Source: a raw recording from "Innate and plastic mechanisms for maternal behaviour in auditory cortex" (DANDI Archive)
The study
Isolated mouse pups emit ultrasonic distress calls, and virgin females can come to retrieve them while co-housed with a mother and litter. The authors imaged auditory cortex of female mice during tones, recorded pup calls and calls morphed in tempo, to ask how much call sensitivity is innate and how experience and oxytocin shape it.

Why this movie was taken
It is one of many recordings made to compare stages of co-housing. Mouse NV39 (C57BL/6 virgin female, tested for retrieval every 12 hours) had just begun to retrieve. Pup calls with changed intervals between syllables were played; the session name lists calls j6a and j1a. Sound times are not stored, so no brightening can be tied to a call. One grey panel: in vivo two-photon imaging of a calcium indicator (not named) in excitatory neurons; cells brighten as calcium rises with firing. Imaging rate 3.9 Hz; 59.14 s excerpt, raw frames 85-318 of 820. Running mean of 3 frames (0.8 s) blurs fast events; slight smoothing, fixed contrast, enlarged 1.5-fold. Motion and bleaching are uncorrected, so tissue shifts can mimic signal changes. Scale and orientation unknown. Not selected for content; may be uneventful.

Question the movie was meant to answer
Do excitatory neurons change brightness while tempo-morphed pup calls are played at this stage, and if so which ones and when?

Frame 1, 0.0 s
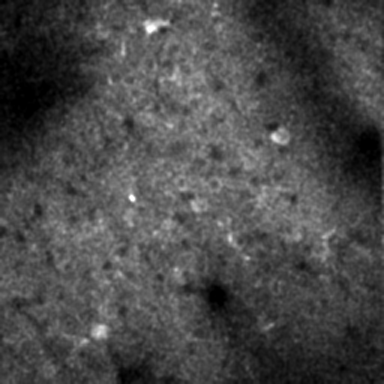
The excitatory neurons of this patch of auditory cortex sit in a dense mesh of dendrites and axons, and most of them are quiet now. That mesh, the neuropil, supplies the diffuse calcium-indicator glow, while many cell bodies are barely brighter than it or appear as small dark gaps. A few neurons show as faint rings with dark centres, as expected when the indicator fills the cytoplasm but is kept out of the nucleus. The broad dark bands and the round dark patch are probably surface and penetrating blood vessels, which absorb light and feed the tissue.

When a neuron fires, voltage-gated channels admit calcium; the indicator brightens within a fraction of a second and typically fades over a second or so. In other work, layer 2/3 neurons respond sparsely to sound, so call responses would probably appear in scattered cells. The experiment asks whether neurons in a female that has just begun retrieving accept pup calls with altered syllable timing.

A few cell bodies already stand out, including one beside the large vessel band and one with a short process. One frame cannot separate firing from high indicator expression or poor health, and the tiny, intense spot may be debris or a bright process.

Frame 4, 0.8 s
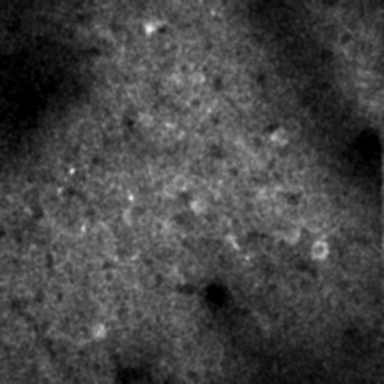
Several neurons are probably clearing calcium taken on just before the movie begins, while one new neuron starts to load. The cell body beside the vessel band, the one with a short process, a third near the lower vessel and the tiny intense spot all dim smoothly in place. Pumps and buffers clearing a spike-driven load would do this. The spot's rapid fading makes debris unlikely, so it is probably a piece of active dendrite or axon.

Within the same 0.8 s a neuron resolves into a sharp ring, cytoplasm around a dark nucleus, and its signal above the surrounding neuropil roughly doubles. A branched process that lay beside it fades meanwhile, so it may belong to another cell.

The tissue slips only very slightly sideways, and the faint rings and dark gaps elsewhere stay recognisable. A change of depth large enough to swap one set of neurons for another is therefore unlikely, although a smaller one is not excluded. If the ring cell goes on brightening while these landmarks hold, a burst would be the clear explanation.

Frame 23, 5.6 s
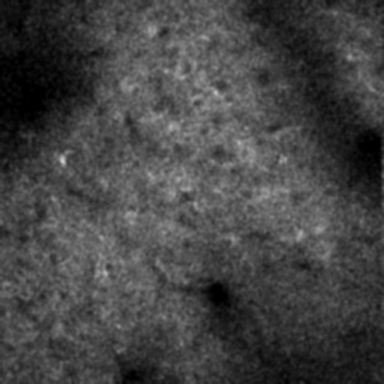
The ring-shaped neuron very probably fired a burst. Its cytoplasm keeps brightening to a peak at about 2.0-2.3 s, when a thin process, probably a dendrite, also lights up from the cell body, and most of the signal is gone by about 4.1 s. This rise and slower decay fit calcium entering with spikes, then being pumped out and buffered. Nearby silent rings and gaps change little, so movement does not explain it.

A second neuron, near the opposite vessel, very probably fires about a second later. It brightens as a ring from 2.3 s, peaks near 3.1 s and fades in place over the next two seconds. Meanwhile the cells that were bright at the start continue to sink into the neuropil. Such scattered, staggered signals fit sparse coding, though none can be tied to a call.

Between about 5.1 and 5.9 s the whole tissue slips sideways by roughly a quarter of a cell body, perhaps because the mouse moves. Several rings blur together at 5.6 s, so the ring cell's final disappearance is not just calcium decay.

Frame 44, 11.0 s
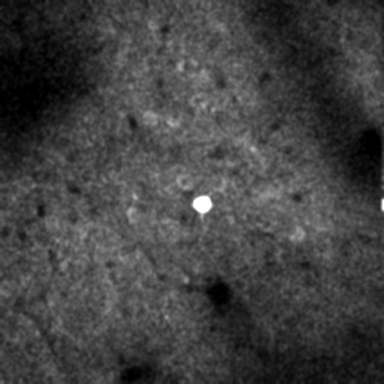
One neuron near the middle of the patch very probably fires two bursts, the second much stronger, while most somata stay quiet. Its soma emerges from about 6.1 s, peaks near 6.9 s as a bright ring with a dimmer nucleus, and falls back by 8.4 s. It loads again from 8.7 s, reaches the display limit by 9.5 s and stays there at 11.0 s, with a short process below, probably a dendrite. Nearby rings and dark gaps change little, so calcium entry explains both rises better than movement. Because the display clips, the filled nucleus is not evidence of damage, and the peak cannot be read.

The first burst comes with a wider flare: thin processes and small intense spots light up across the patch from about 5.6 s and mostly fade by 7.4 s. They begin as the tissue's sideways slip ends. The silent rings are back in view with nearly their usual contrast, so most of these are probably calcium in dendrites or axons rather than a new plane. Movement, arousal or a sound could have driven them. The spot at the image edge tracks the mid-patch neuron along the same scan line, so it may be a scanning echo.

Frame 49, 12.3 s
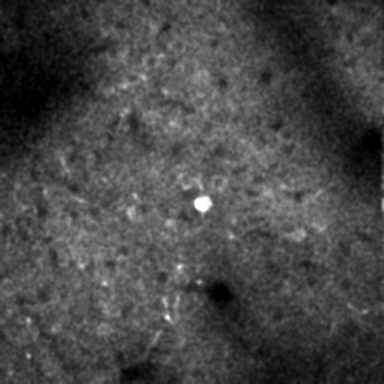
The strongly active neuron still holds a large calcium load but is probably already clearing it. Its soma stays clipped, yet the clipped area shrinks steadily, to about half by 12.3 s, when the process below it is also almost lost. Pumping of a large load, perhaps slowed by some remaining spikes, would do this. The edge signal dims with the soma, which supports the scanning echo.

Around it, thin dendrites or axons light up. Near the penetrating vessel, one faint spot brightens from about 11.3 s, gains a short stalk by 11.8 s and has a second branch beside it by 12.3 s. Over the last half second, other processes and spots brighten far away, and the neuropil itself rises by several per cent. The silent rings and dark gaps keep full contrast and their places, so a shared rise of calcium in many fine processes fits better than a slow depth drift. Common input or a change in arousal could produce it, but nothing here shows which. No other soma shows a convincing burst.

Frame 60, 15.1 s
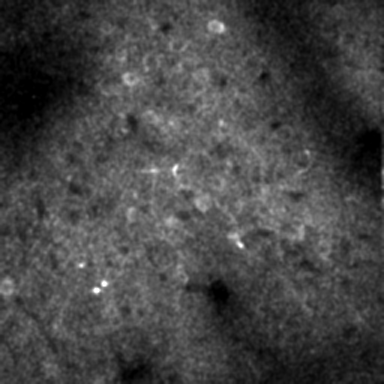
The strongly active neuron is now clearing its calcium. Its soma comes off most of the display limit by 12.8 s and dims smoothly over the next two seconds. It keeps its position while the rings just above it remain visible, and is modestly above the neuropil by 15.1 s. This is decay after a burst, and the dimmer interior that reappears fits an intact, indicator-poor nucleus.

A branched dendrite or axon near the far vessel lights up along several arms at about 13.8 s and is gone by 14.6 s. Two neighbouring spots deep in the patch flare from 13.8 s and remain intense. Many dark cell bodies and rings hold their places, so these flashes are probably calcium in processes, although very small depth movements remain possible.

From 14.1 s one soma near the vessel band, apparently the second cell that fired near 3 s, gradually brightens into a ring. Another appears abruptly by 15.1 s near the opposite vessel. Both are probably firing, but each needs a visible decay in place to confirm it.

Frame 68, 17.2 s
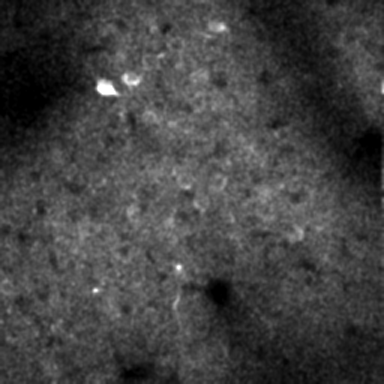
A neuron at the edge of the vessel band very probably fires a strong burst, loading its soma with calcium. It is barely visible at 15.9 s, shows faintly at 16.1 s and is near the display limit by 16.6 s. The ring-shaped neuron next to it stays in place and brightens less, so it is probably adding a smaller load of its own. The true rise may be faster, because averaging stretches it. A spot appears at the image edge on this neuron's scan line too, strengthening the scanning-echo reading.

The neuron that appeared abruptly by 15.1 s peaks near 15.6 s and has lost over half of its signal by 17.2 s, still in the same place. That is the decay needed to call it a burst.

Of the paired spots, one clears steadily, while the other dims by about 16.0 s, flares again near 16.7 s and then falls. Two spots so close together with different histories probably belong to different processes, or to separately active sites on one. A new spot and thin process near the penetrating vessel may be active too. Rings and dark gaps keep their contrast, so drift is a minor factor here. These somatic bursts are staggered, in keeping with sparse firing.

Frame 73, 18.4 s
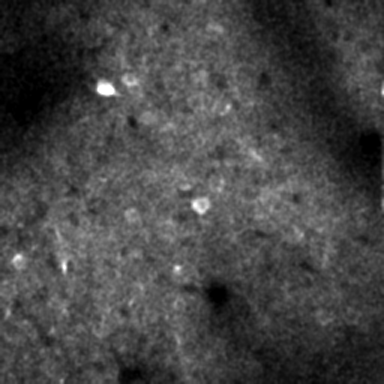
The mid-patch neuron just below the pair of faint rings very probably fires again. It appears to be the cell that burst around 10-12 s and then cleared its calcium. Its soma is barely visible at 17.4 s, forms a ring at 17.7 s and peaks near 18.2 s, with decay only just starting at 18.4 s. The nucleus stays dimmer and most of the signal is below the display limit, so this calcium load is probably smaller than the last. One of the rings above it also brightens, by about a fifth, and the tissue begins a small slip at the end. The mid-patch rise of about three quarters is much larger, so movement alone is unlikely.

The neuron at the vessel band's edge stays clipped, so its calcium remains high. Its ring-shaped neighbour shows fine processes around 17.7-17.9 s, then dims, as does the soma near the opposite vessel; decay and slight defocus could both contribute.

Farther away, a streak-like process brightens from 17.7 s and a small soma from 18.2 s. Both may be active, but several outlines change with the slip, so drift remains possible there.

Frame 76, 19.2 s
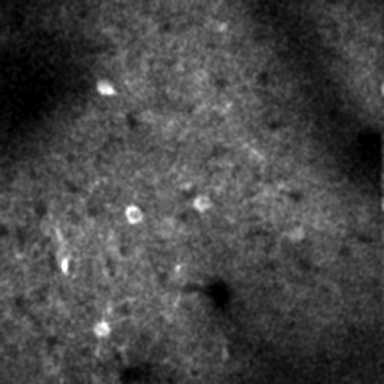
Two more neurons load with calcium, while the cells that fired just before them begin to clear theirs. The clearer case lies to the side of the mid-patch neuron: its soma holds its place as a faint ring until 18.9 s, then jumps to a bright ring around a dark nucleus by 19.2 s. A cell already in focus that brightens so abruptly has very probably fired.

The second neuron, deeper into the patch near the lower vessel, emerges from 18.7 s and brightens steadily, with thin dendrites radiating from its soma. Calcium spreading with back-propagating spikes could light these branches, but no soma was evident at 18.4 s, so a depth shift may contribute. Averaging could stretch a sudden onset into this ramp.

The vessel-edge neuron comes off the display limit by 19.2 s and the mid-patch neuron dims in place, both fitting clearance. The small soma suspected of firing fades within about half a second, while the vessel-edge cell's ring-shaped neighbour also vanishes, so defocus probably adds to decay there. The streak-like process stays bright.

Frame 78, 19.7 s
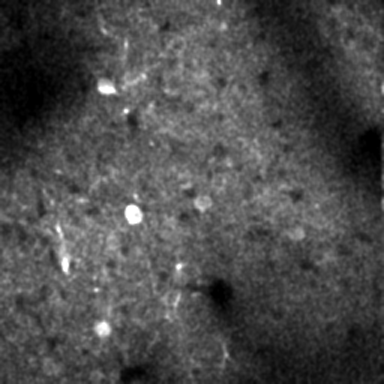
Activity is spreading beyond single somata: fine processes light up in many places at 19.5-19.7 s and the surrounding neuropil begins to brighten. The faint rings stay in view and the dark gaps stand out more strongly, so this is probably calcium rising in many dendrites and axons, not a new focal plane. It follows a small sideways slip of the tissue at about 19.2 s, so a movement, or whatever provoked it, may share the cause.

The neuron beside the mid-patch cell is still loading. Its soma was a bright ring at 19.2 s, its rim clips by 19.5 s, and by 19.7 s only a speck of the dark nucleus remains. A small spot just beyond the soma brightens with it and may be its proximal dendrite. The mid-patch neuron stays loaded but below its peak near 18.2 s, so the two cells' bursts are staggered.

The vessel-edge neuron brightens again by 19.7 s, so its clearance has paused, perhaps through new spikes, although recovery from the slip could contribute. Deeper in the patch, the second neuron's soma stays bright while its radiating dendrites mostly fade, and the streak-like process lengthens and brightens.

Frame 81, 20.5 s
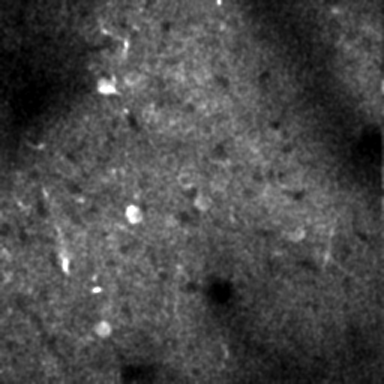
The patch reaches a shared peak of activity near 20.0 s. The neuropil is about a tenth brighter than a second earlier, more in some regions than others, and many short processes and spots flare within half a second. An uneven rise, with rings and dark gaps at full contrast, points to calcium in many fine dendrites and axons rather than to a change in focus or illumination. A sound, a movement or arousal could recruit them together; the frames do not say which.

The somata loaded just before this are already past their peaks. The neuron beside the mid-patch cell stays clipped at first, then a notch opens on one side and the dimmer interior spreads by 20.5 s. The neuron near the lower vessel fades steadily in place to an even disc, and the mid-patch neuron sinks closer to the neuropil. The vessel-edge neuron stays loaded, with a branched process lit above it.

A pair of small spots between these cells brightens from about 20.0 s, one until clipped; the brighter sits where one of the earlier paired spots flared. The streak-like process loses calcium unevenly: its thin arm fades while the thick end stays bright. Thin branches, with more membrane per volume, usually clear faster.

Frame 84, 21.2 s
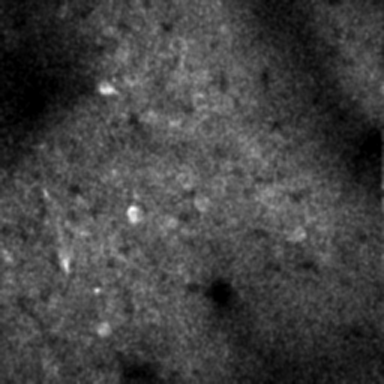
The active neurons keep clearing calcium, and no soma shows a convincing new burst. The vessel-edge neuron, still loaded at 20.5 s, now dims in place: its clipped area shrinks by 21.0 s and is smaller again by 21.2 s. The neuron beside the mid-patch cell dims too, with one side of its soma staying brightest, and the lower-vessel neuron is also fading. Their differing rates could reflect different spike loads and clearance.

The brighter of the paired spots shrinks to a faint point without moving, and its partner is lost by 20.7 s. A rise and fall within about a second fits a brief calcium transient in a dendrite or axon. The streak's thick end now fades as well.

The wider flare ends at the same time. The branched process above the vessel-edge neuron and the thin one beyond the penetrating vessel disappear, and the neuropil falls back by about a tenth, so dark gaps look less deep against it. The silent rings keep about their usual contrast, which makes shared calcium clearance a better explanation than defocus, although a small shift could still alter individual decay rates.

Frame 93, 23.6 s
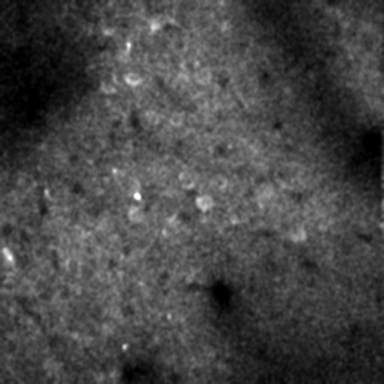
The mid-patch neuron probably fires another, more modest burst. Its soma holds its place as a faint disc at 21.5 s, brightens by 22.0 s, peaks near 22.5 s with a short process below it, and fades only slightly by 23.6 s. The pair of rings above it sharpens a little around the same time, but brightens far less.

Beside it, the neighbouring neuron clears to a faint ring while the spot just beyond its soma becomes clipped by 22.0-22.5 s and stays so. This opposite behaviour weakens the earlier idea that the spot is simply its dendrite sharing the same calcium load. It probably carries its own transient, in a local dendritic segment or another cell's process.

The vessel-edge neuron keeps sinking, as expected for clearance, while its ring-shaped neighbour reloads from about 22.0 s and is brighter still at 23.6 s. A branched process farther along the patch, where a soma with a short process was bright at the start, rises to a peak near 23.0 s and dims by 23.6 s. The tissue creeps slowly sideways, but rings and dark gaps keep their contrast, so these opposite changes in neighbouring cells reflect calcium more than depth.

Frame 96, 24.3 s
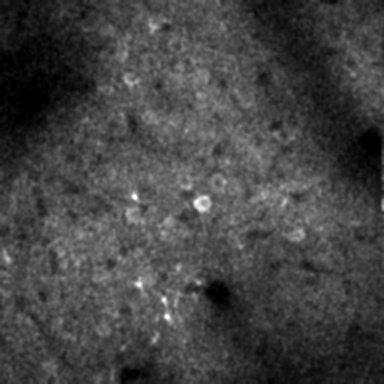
The mid-patch neuron is probably taking on more calcium before it has cleared its last load. Its soma stays a dim, filled disc through 24.1 s, then becomes a bright ring around a darker nucleus by 24.3 s. New spikes could add this cytoplasmic signal, but the plane has probably also moved toward the middle of the cell: one ring above it had already sharpened by 24.1 s, and the other, plus a faint third, follows by 24.3 s. Those neighbours brighten much less, so focus alone seems insufficient; a decay in place would help settle it.

Beside the penetrating vessel, spots strung along thin processes brighten from 23.8 s, before most of the rings change. They could be varicosities of an active axon or parts of a dendrite, though drift may reveal them too. The streak-like process and the thin process near the vessel band fade meanwhile, and the whole tissue slips slightly sideways, so real movement accompanies any firing.

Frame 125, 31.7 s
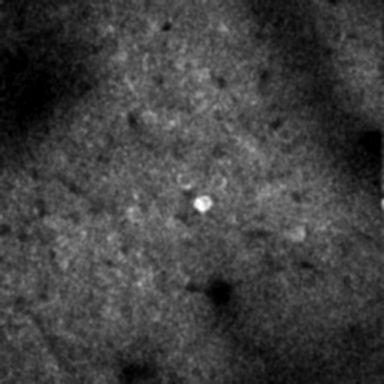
The mid-patch neuron very probably fires its longest burst so far, settling the doubt about its rise at 24.3 s. Its soma is clipped from 24.6 s with a thin dendrite below, stays loaded through 28.2 s, then dims in place by about 30.2 s. Several seconds of high calcium suggest repeated spiking. It then loads again: the soma brightens sharply from 30.5 s, peaks near 31.2 s and is already falling at 31.7 s, so a separate, shorter burst has followed. The rings above it stay modest throughout, so focus cannot explain its cycle.

Beside the penetrating vessel, a second neuron very probably fires: a small spot at 28.2 s becomes a bright soma with several radiating branches by 28.7-28.9 s, which fades by 30.5 s and is nearly gone by 31.7 s. Rings and dark gaps keep their contrast as it appears, favouring calcium over a depth shift. The nearby beaded processes, active from 24 s and faded by 26.9 s, partly return with this soma, so some may be its dendrites.

The streak-like process seen earlier also flares again from about 29.2 s, peaks near 30.0 s and fades within a second.

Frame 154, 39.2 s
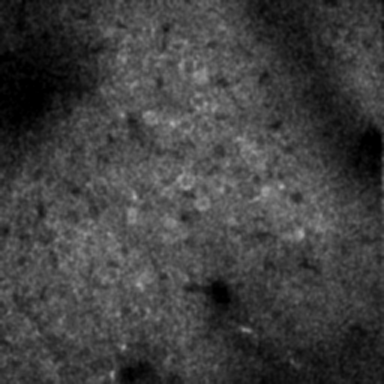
The mid-patch neuron finally clears its large calcium load. Its soma, still bright at 31.7 s after its latest burst, dims in place by 33.0 s and is faint by 34.3 s. It ends at 39.2 s as a weak ring around a dark nucleus, with only a slight rise near 37.4 s and no convincing new burst.

The spot just beyond the neighbouring soma loads from 33.5 s, is clipped by 34.1 s, shrinks by 35.3 s, then persists as a faint short process. That soma stays modest throughout, strengthening the view that the spot carries its own calcium transient, in either a local dendritic segment or another cell's process.

Near 35.1 s a crescent brightens along the lower rim of the mid-patch soma, with a short process and small spots close by, and all fade by about 36 s. The rings above weaken briefly, so a small shift may contribute, but other dark gaps hold. Calcium in dendrites crossing the quiet soma is therefore at least as likely as a change of plane. Other short-lived events include a curved process near the vessel band at 36.6 s and a spot near 37.4 s where the branched neuron by the penetrating vessel had fired. Calcium in processes probably accounts for much of this.

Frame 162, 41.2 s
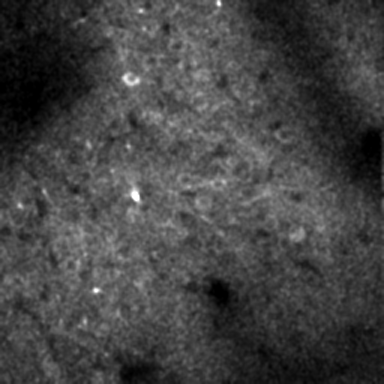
A short process deep in the patch very probably carries a brief calcium transient: it is faint at 39.4 s, clipped by 39.9 s, dimmer in place by 40.5 s and nearly gone by 41.0 s. A stretch of dendrite could do this as local channels or arriving spikes admit calcium, which is then pumped out.

The spot beside the faint neighbouring soma, at the same place as before, loads again from 39.9 s. It is clipped by 40.2 s and becomes a larger oval by 41.0 s, while that soma stays dim, further supporting a separate calcium source.

Near the vessel band, a neuron goes from faint at 40.5 s to a bright ring by 41.2 s. It is the ring-shaped neighbour of the vessel-edge neuron and is very probably firing again. The tissue does slip between about 39.7 and 40.7 s, when the mid-patch rings fade. By 41.0 s the rings and dark gaps have regained full contrast, so the long thin processes crossing their region then, and the several spots that flare by 41.2 s, are more likely calcium in dendrites or axons than a change of plane. A decay in place would confirm the ring cell's burst.

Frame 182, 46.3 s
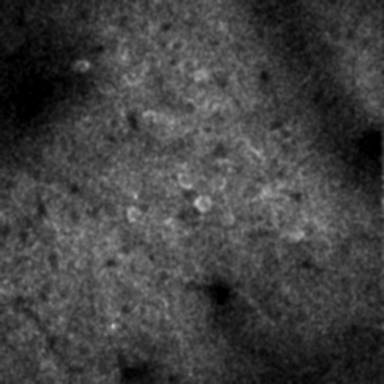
The ring-shaped neuron near the vessel band very probably did fire: its soma peaks near 41.7 s and dims in place through 43.3 s. It then joins a shared event. Around 44.3-44.5 s this neuron rebrightens, the mid-patch neuron takes on modest calcium, a soma at the vessel band's edge begins to load, and the spot beside the faint neighbouring soma refills, all within about half a second. The faint rings and dark gaps keep full contrast at that moment, although the tissue has just slipped slightly. Near-synchronous calcium entry therefore fits better than focus, and a common drive such as sound, movement or arousal could explain it.

Each structure then clears at its own pace. The ring cell falls to a faint ring by 46.3 s. The vessel-edge soma peaks near 45.1 s and fades, so a burst is likely. The spot shrinks from clipped to a faint point without its neighbouring soma having followed it either time, again favouring a separate source.

The mid-patch neuron dims by 45.6 s and recovers slightly by 46.3 s, perhaps with a few more spikes.

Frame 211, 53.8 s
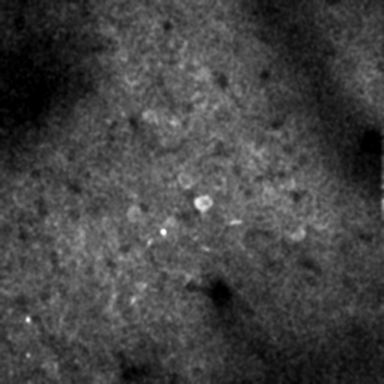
The mid-patch neuron reloads with calcium in repeated bursts while nearby somata stay dim. Its soma is a modest ring at 47.6 s, clips near 49 s, is a dimmer, filled disc at 50.2 s, peaks again near 52 s, dips by 53.3 s and is rising once more at 53.8 s. Silent rings and dark gaps keep their average contrast at the first dip and lose only a little at the second. Separate volleys of spikes therefore explain the cycle better than one long load seen through changing focus.

A small spot near another faint soma, closer to the mid-patch neuron than the spot followed earlier, flares to clipping at 53.5-53.8 s after being absent at 52.5 s. That soma does not brighten with it, so this second site also shows calcium in a process, apparently without its nearest soma. Short processes and spots flare nearby and farther away at the same moment, just after a small slip of the tissue, while the rings are sharp. A shared rise in fine processes is the likelier reading.

A beaded process near the penetrating vessel shows only briefly around 48.4-48.9 s, and the soma at the vessel band's edge is lost by 47.6 s, as expected from clearance after its earlier burst.

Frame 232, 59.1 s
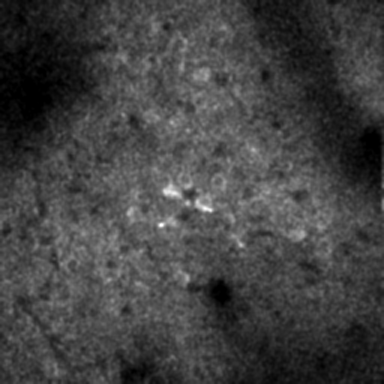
The mid-patch neuron clears most of its calcium load, then bright segments flare beside its quiet soma. After a last rise near 54.3 s the soma dims by 55.6 s, rebounds slightly at 56.3 s, perhaps from a few spikes, and is a faint ring by 58.4 s. By 59.1 s one segment lights along its lower rim, where a crescent flared near 35 s, and another just below the ring above, across a dark cell body. The rings and this faint soma stay in place, so calcium in dendrites, possibly another cell's, is likelier than drift. No decay is seen before the movie ends.

A branched process on the other side of the mid-patch soma brightens from 54.0 s and fades by 57.3 s. At 55.6 s a thin curved process runs from near the soma toward it, so it may be that neuron's dendrite. Against this, the same place also lit near 1.5 and 15 s, when the soma was not loading.

The soma at the vessel band's edge takes on a small load near 54.5 s. The small spot seen at 53.8 s vanishes by 54.8 s, and a nearby but slightly displaced one appears at 58.4 s, so they may be different sites. Somatic activity thus stays sparse, but cannot be assigned to calls.

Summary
Excitatory neurons here sit in a glowing neuropil and mostly stay quiet; when one spikes, calcium enters, the indicator brightens, and the load then clears, with fitted decay times of about 1-2 s. At the start several structures are already clearing earlier loads. A ring-shaped neuron peaks near 2 s. The mid-patch neuron is the most persistent: it loads near 7 s, at 9-12 s, 18 s and 22.5 s, for several seconds from 24.3 s, near 31 s and 44.5 s, and around 49, 52 and 54 s. The vessel-edge neuron (16.6 s), its ring-shaped neighbour (3, 15-18, 41.7 and 44.5 s), a soma near the opposite vessel (15.6 s), the mid-patch cell's neighbour and the lower-vessel neuron (near 19-20 s), and a branched neuron by the penetrating vessel (28.9 s) also fire. Strong somatic bursts are mostly staggered, but many fine processes flare together, most clearly near 20 s, when the neuropil also brightens by about a tenth. The tissue slips sideways several times. Once that is allowed for, silent rings and dark gaps keep nearly constant contrast, so most brightening is calcium, not a changed plane; brief dips, chiefly at 5.5 and 40 s, remain uncertain.

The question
Partly. A few excitatory neurons do change brightness. The clearest are the mid-patch neuron, which is modest at 15.1 s, bright at 31.7 s and weak by 58.4 s, and its neighbour, which is faint at 15.1 s, clipped at 20.5 s and faint again at 31.7 s. The mid-patch rings and a soma nearer the opposite vessel remain modest, arguing against a purely optical cause. Which cells and when can therefore be read approximately. Whether pup calls or their altered tempo drove them cannot, because sound times are missing, and one recording cannot show what retrieving experience changed. Clipping hides peak sizes, and averaging softens onsets.

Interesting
1. The mid-patch neuron reloads repeatedly at irregular intervals while its neighbours stay dim. In another recording of this field at the same stage, a neuron at this place is quiet for about 15 s, then loads repeatedly for over 30 s, so strong expression alone is unlikely. It could be stimulus-selective or spontaneously bursting. In other work, about 5% of layer 2/3 auditory neurons burst to a trained sound (PMC7459331). I am confident that it is active, not why. Aligning motion-corrected traces to sound times and silent trials would separate these.

2. A spot beside a faint soma is bright at the start and flares at 22-24 s, 34 s, 40-43 s and 44.5 s, always in the same place, and that soma does not follow. It could be a local dendritic calcium event or another cell's process. Its independence is fairly likely. A spot at 53.8 s is a different site. Volumetric imaging with sparse labelling would trace the parents.

3. Flares across the patch cluster in time, and tend to begin about half a second after a sideways slip of the tissue (near 5.4, 19, 24, 40 and 44 s). The link is stronger than in time-shifted data here, but weak in the second recording of this field and absent in another mouse, so I am unsure. Elsewhere, about 6% of auditory cortex excitatory neurons change activity with spontaneous whisking, which comes with body twitches, and tones can trigger the same movements (PMC13326863). Calls, arousal or movement could therefore all contribute; face and pupil video with sound times would test it.

